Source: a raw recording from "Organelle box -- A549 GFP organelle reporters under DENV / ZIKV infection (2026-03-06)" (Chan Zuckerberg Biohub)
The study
Live A549 human lung adenocarcinoma cells, each well carrying one GFP-tagged organelle marker, were imaged in 3D every 6 hours on a spinning-disk confocal, with dengue virus, with Zika virus, or uninfected (two wells).

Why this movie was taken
It is one of 9 fields from dengue well C3 for the VPS35 marker, collected as part of a survey of organelles under infection; it was not chosen for what it shows. Left: GFP-tagged VPS35, a marker for retromer / endosomes, as the archive's maximum projection, which may not span the cells' whole depth; gamma 0.7, fixed contrast, brightest parts can saturate. Right: label-free phase of the same field, reconstructed from brightfield, one plane. 0.353 µm per pixel. Four frames, at 0, 6, 12 and 18 h after the first; filming began a few hours after virus was added, exact delay and dose not given. No channel reports which cells are infected. Cells can move, divide or detach unseen between frames. Bleaching, drift and focus are uncorrected. Fields of one well may overlap and are not independent replicates.

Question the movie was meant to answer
Do the distribution or brightness of VPS35-GFP, or the shape and number of cells, change over 18 h in a dengue-exposed well, and does any change differ from uninfected wells?

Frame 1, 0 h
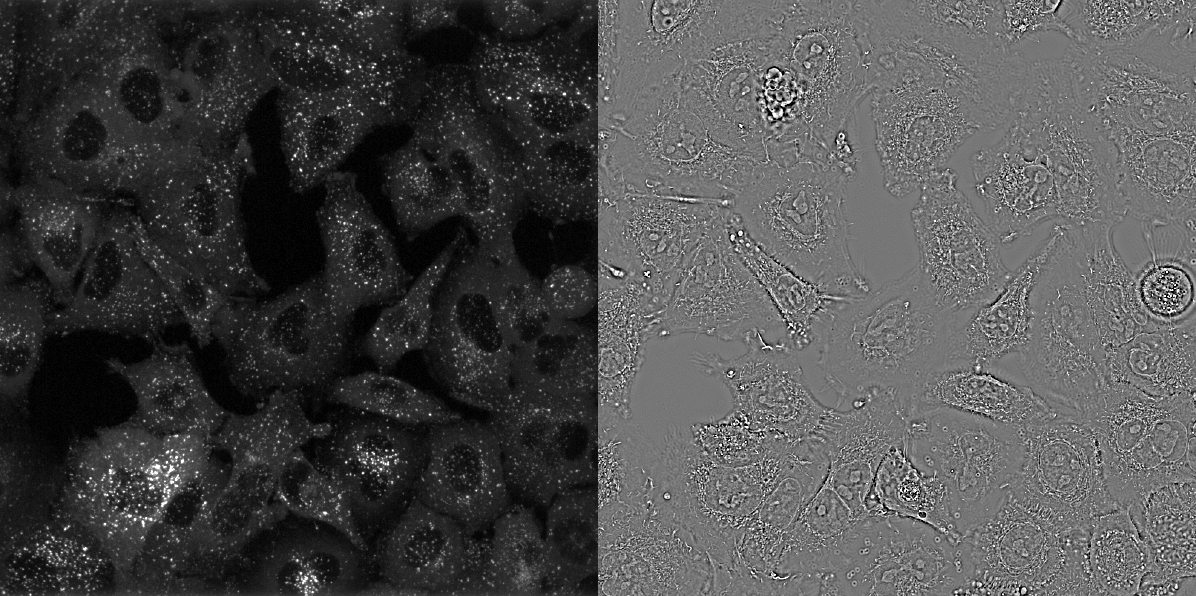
Each A549 cell runs an endosomal sorting system whose core is retromer, a trimer of VPS35, VPS26 and VPS29. Work in other cells shows that Rab7 and sorting nexins recruit it from the cytosol to endosomes [PMC6031384], where it rescues receptors and transporters from degradation and returns them to the Golgi or plasma membrane. Dengue enters through this pathway, fusing from acidified endosomes before replicating on ER membranes, so the experiment asks whether exposure redistributes retromer or harms the cells.

At this point retromer is in both its expected pools: VPS35-GFP marks many separate puncta, probably endosomes, over a dim cytosolic haze that spares the nuclei. Puncta lying over nuclei are probably endosomes above or below them, merged by projection. In most cells the endosomes are dispersed out to thin margins, but a large cell beside the lower-left gap packs larger, brighter puncta next to its nucleus over a haze about three times the typical level, which favours higher expression there. A few others cluster similarly over a dim haze, including two near the bottom whose clusters sit in the cleft of a two-lobed nucleus; in those, more endosomal load, stronger recruitment or early infection remain open.

The layer is mostly spread and adherent, with open gaps. One rounded cell may be dividing or detaching, and a vesicle-filled clump in phase is probably a dying cell's remains. Infection was already possible hours ago, so this is no pre-infection baseline.

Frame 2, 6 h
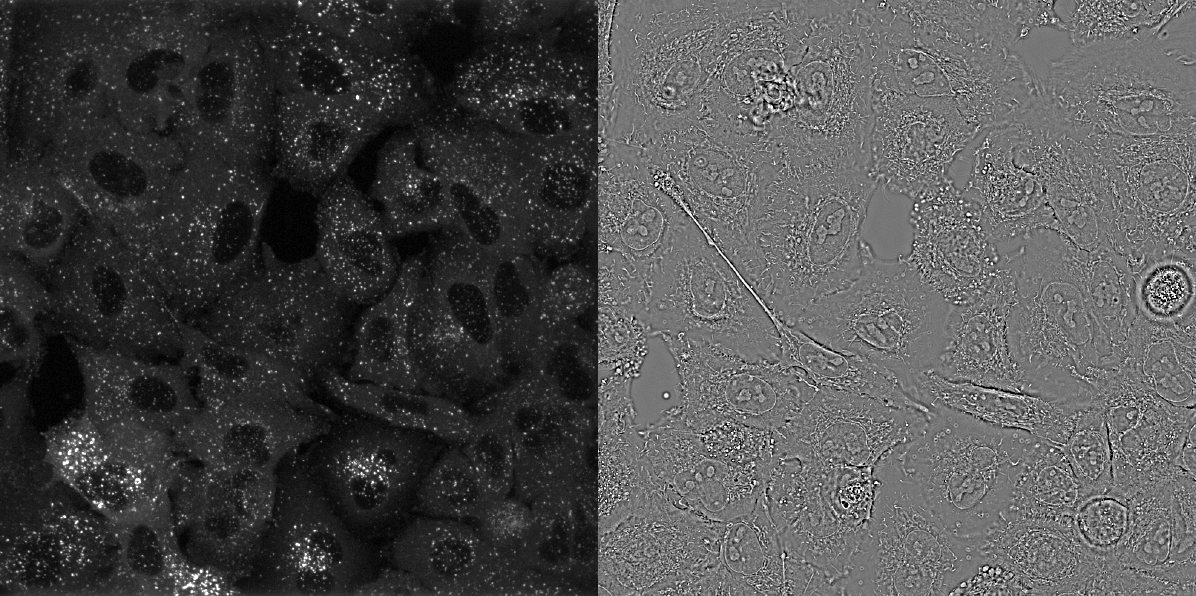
The A549 cells are mainly closing the gaps in their layer: neighbours have spread into the lower-left and central openings, and cell-free area falls from about 10% to 3% of the field, probably by lamellipodial crawling. One slender cell has moved its body away and trails a long, thin tail, as migrating cells do when the rear is slow to detach. This shows motile, adherent cells rather than widespread virus-induced damage.

Retromer stays on dispersed endosomes in most cells. In what is probably the same bright cell beside the lower-left gap, the VPS35-GFP puncta have moved from the far side of the nucleus to the gap side, as if the endosomes reoriented toward the opening the cell is entering. They are no larger overall than before, but one is now a clear ring about 2 µm across, as expected if retromer coats the limiting membrane of a swollen endosome. Fusion or impaired tubule fission could enlarge an endosome, but so could overexpression or infection. A second cell with equally bright puncta has appeared just inside the lower edge of the field.

A rounded cell remains where one stood at 0 h; if it is the same cell, ordinary mitosis is unlikely. Another has appeared at lower right, its fate still open.

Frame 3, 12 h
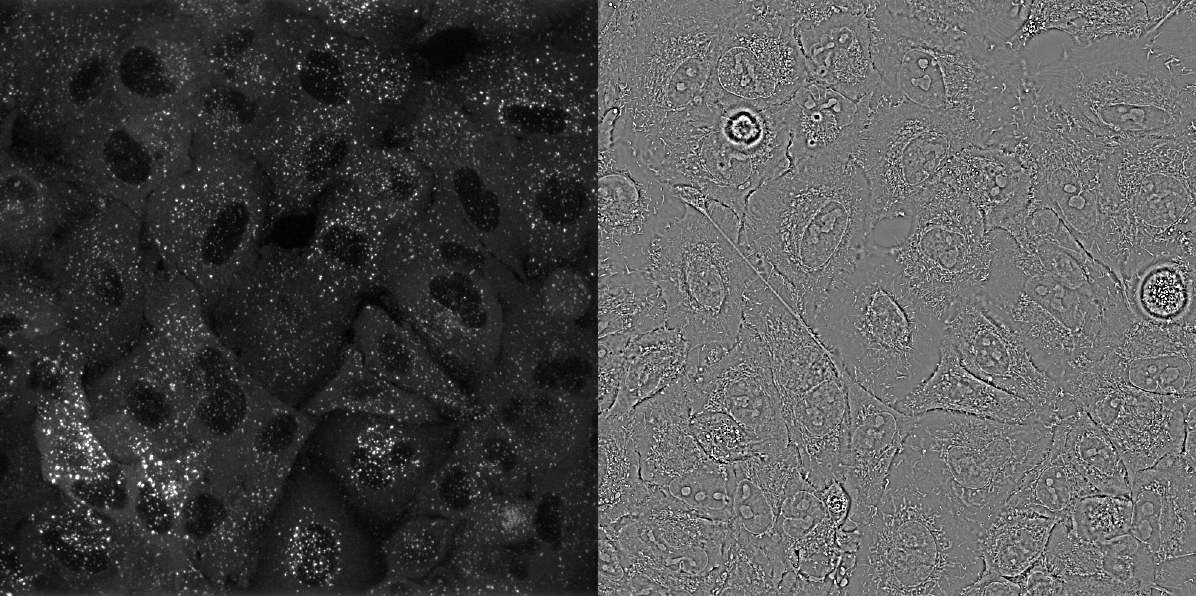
The A549 cells have nearly completed the sheet: neighbours now fill the lower-left gap and the central one has shrunk again, so motility and adhesion persist 12 h into filming. The long tail is thinner but still strung between cells, suggesting its tip remains anchored.

Retromer distribution is mostly unchanged, but two cells with compact juxtanuclear clusters now hold looser VPS35-GFP puncta around and over their nuclei: half of the punctate signal lay within about 5 µm of its centre at 6 h and now takes about 8 µm. Microtubule motors probably spread these endosomes outward, which argues against steady perinuclear collapse. In the lower cell the nucleus is now one large, smooth oval where two lobes showed before, so preparation for division is one possible trigger. Their cytosolic haze is dim, so simple overexpression fits poorly; stronger membrane recruitment or lysosomal autofluorescence could explain the bright puncta. Two bright-puncta cells now lie at the former lower-left gap. Their two nuclei were already side by side at 6 h, so no division is needed; the bright cell from the lower edge may have moved in, or endosomes may have spread across a shared cytoplasm.

The rounded cell at right persists, making ordinary mitosis still less likely, whereas the lower-right one has partly flattened over a dense VPS35 patch. The vesicle-filled clump is replaced by a compact ball a short way off, which shows no round VPS35-GFP body as the rounded cell does, so it is probably the same remains rather than a rounding cell. A cell at right, whose nucleus was oval, now has that nucleus indented beside its VPS35 cluster.

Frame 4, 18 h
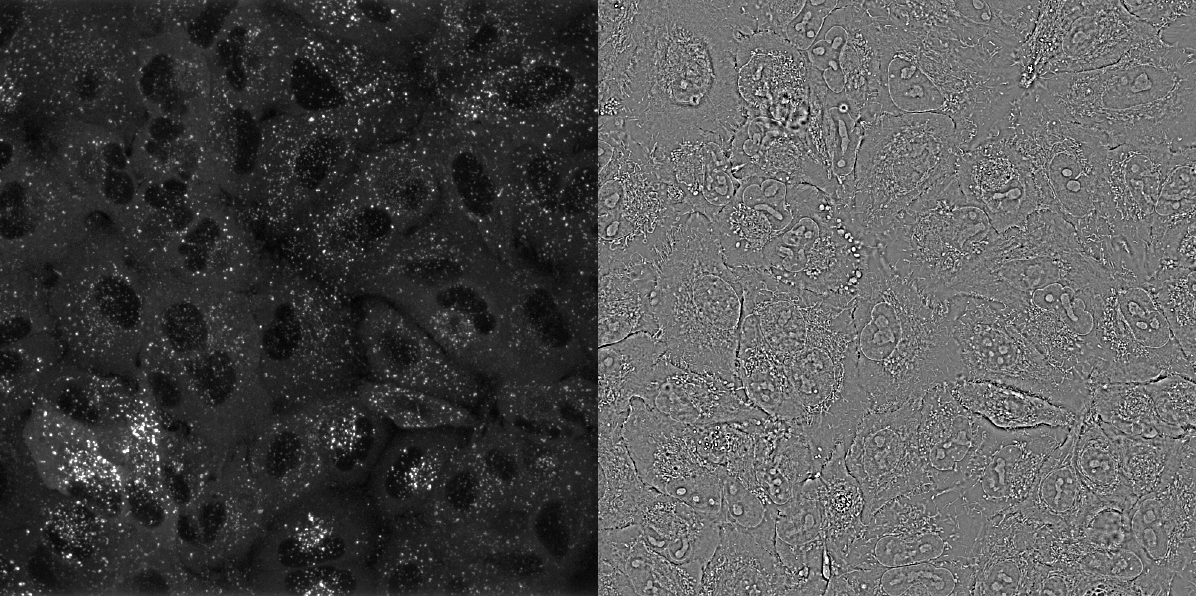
The A549 cells have become a near-continuous sheet: the central opening is closed and the long tail is gone, probably retracted or broken. Nuclei look smaller and are more closely packed; roughly 50 can now be picked out by eye against just under 40 at the start, which points to division or inward migration, not net loss.

The two cells with loosened puncta at 12 h are replaced by about four smaller ones, each holding a compact VPS35-GFP cluster beside its nucleus, with half the punctate signal again within about 5 µm. Within each pair the nuclei lie toward each other with the clusters on their outer faces, as in sister cells. Both parents probably divided and shared out their endosomes, which then regathered near the microtubule-organizing centre, so the spread at 12 h was transient and says little against perinuclear clustering. The lower-left bright cells keep the raised haze they have had throughout, so high expression, or thicker cytoplasm, still fits there.

The long-lived rounded cell is gone, by detachment or respreading. At lower right a round outline persists in phase with no matching VPS35 patch, so that cell's fate is unclear. The compact ball has become an irregular mass nearby, probably still the same remains. The striking new feature is a group of cells in the upper left whose nuclei are notched, lobed or multiple, several of them cupped around a rounded granular mass; the indented nucleus at right now forms a crescent around its VPS35 puncta. A crowded centrosomal organelle cluster, faulty division or a perinuclear viral compartment could each do this. Lobed nuclei and some cupped around VPS35 clusters also occur in uninfected fields, so the shape alone does not mark infection. Most retromer remains dispersed; only an infection marker could tie any of this to dengue.

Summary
Retromer, built around VPS35, is recruited from the cytosol to endosomes, where in other cells it rescues receptors and transporters from degradation. Here VPS35-GFP marked dispersed puncta, probably endosomes, over a dim cytosolic haze in most A549 cells from 0 to 18 h. The cells meanwhile crawled and spread into the openings in their layer, and cell-free area fell from about 10% to 3%, then 1%, then none. By 18 h they formed a near-continuous sheet with more closely packed, smaller-looking nuclei, consistent with division or inward migration.

A minority behaved differently. Cells beside the lower-left gap kept large, bright puncta over a raised haze throughout, including one ring-shaped compartment at 6 h. Two cells with low haze held compact juxtanuclear clusters at 0 and 6 h, then looser puncta around their nuclei at 12 h. By 18 h about four smaller cells with compact clusters lay there in mirrored pairs, probably their daughters. Several cells, mainly in the upper left, had notched or lobed nuclei by 18 h. A rounded cell persisted from 0 to 12 h and was gone at 18 h, without showing whether it died, respread or left.

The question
This movie answers it partly. Most cells show no lasting change in VPS35-GFP distribution, and median brightness inside cells changed by only a few percent from 0 to 18 h. Local changes do occur: puncta switch sides of the nucleus in a lower-left cell at 6 h, while two other cells' clusters loosen at 12 h and are compact again at 18 h. Cells spread to close the gaps, and nuclei marked by eye rose from just under 40 to about 50, though migration contributes. I see no widespread rounding or loss.

Three uninfected fields, from both control wells, look alike in these respects: cells spread into open space, VPS35-GFP stays on dispersed puncta with occasional bright clusters, and brightness inside cells changes by several percent at most. They began with far more open space (roughly a third of the field or more), so density is not matched. Nothing in VPS35 here clearly separates the dengue-exposed field from controls, but one field without an infection marker, starting after virus addition, cannot exclude an effect in the infected cells.

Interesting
1. Retromer clusters loosen, then compact again across probable division (6 to 18 h): the radius holding half the punctate signal goes from about 5 to 8 µm, then back to about 5 µm in the smaller cells. Endosomes may disperse before division and regather near the daughters' microtubule-organizing centres. Confidence is high for the redistribution, moderate for the link to division. Test: film every 5 to 10 minutes with DNA and centrosome markers, with and without nocodazole.

2. Large, bright puncta stay confined to neighbouring cells at lower left, whose haze is more than twice the typical level from 0 to 18 h. The puncta do not grow overall, though one is a ring at 6 h. Related cells may share high expression; swollen endosomes, infected foci or autofluorescence are alternatives. Confidence is high for the heterogeneity, low for its cause. Test: track lineages, co-stain Rab7, LAMP1 and dengue NS3, and image untagged cells.

3. Nuclei cup around organelle clusters. One at right goes from oval (0 h) to indented (12 h) to a crescent around VPS35 puncta (18 h), and several at upper left cup granular masses at 18 h. Zika, a related virus, builds a toroidal compartment beside the nucleus with the centrosome in its core [PMC13517270]; crowding by ordinary centrosomal organelles or failed cytokinesis could look the same. Lobed nuclei were present here at 0 h and occur in uninfected fields, some around VPS35 clusters. Confidence is high for the shapes, low for a viral cause. Test: stain DNA, lamin, ER and double-stranded RNA, and score infected against uninfected cells blind.

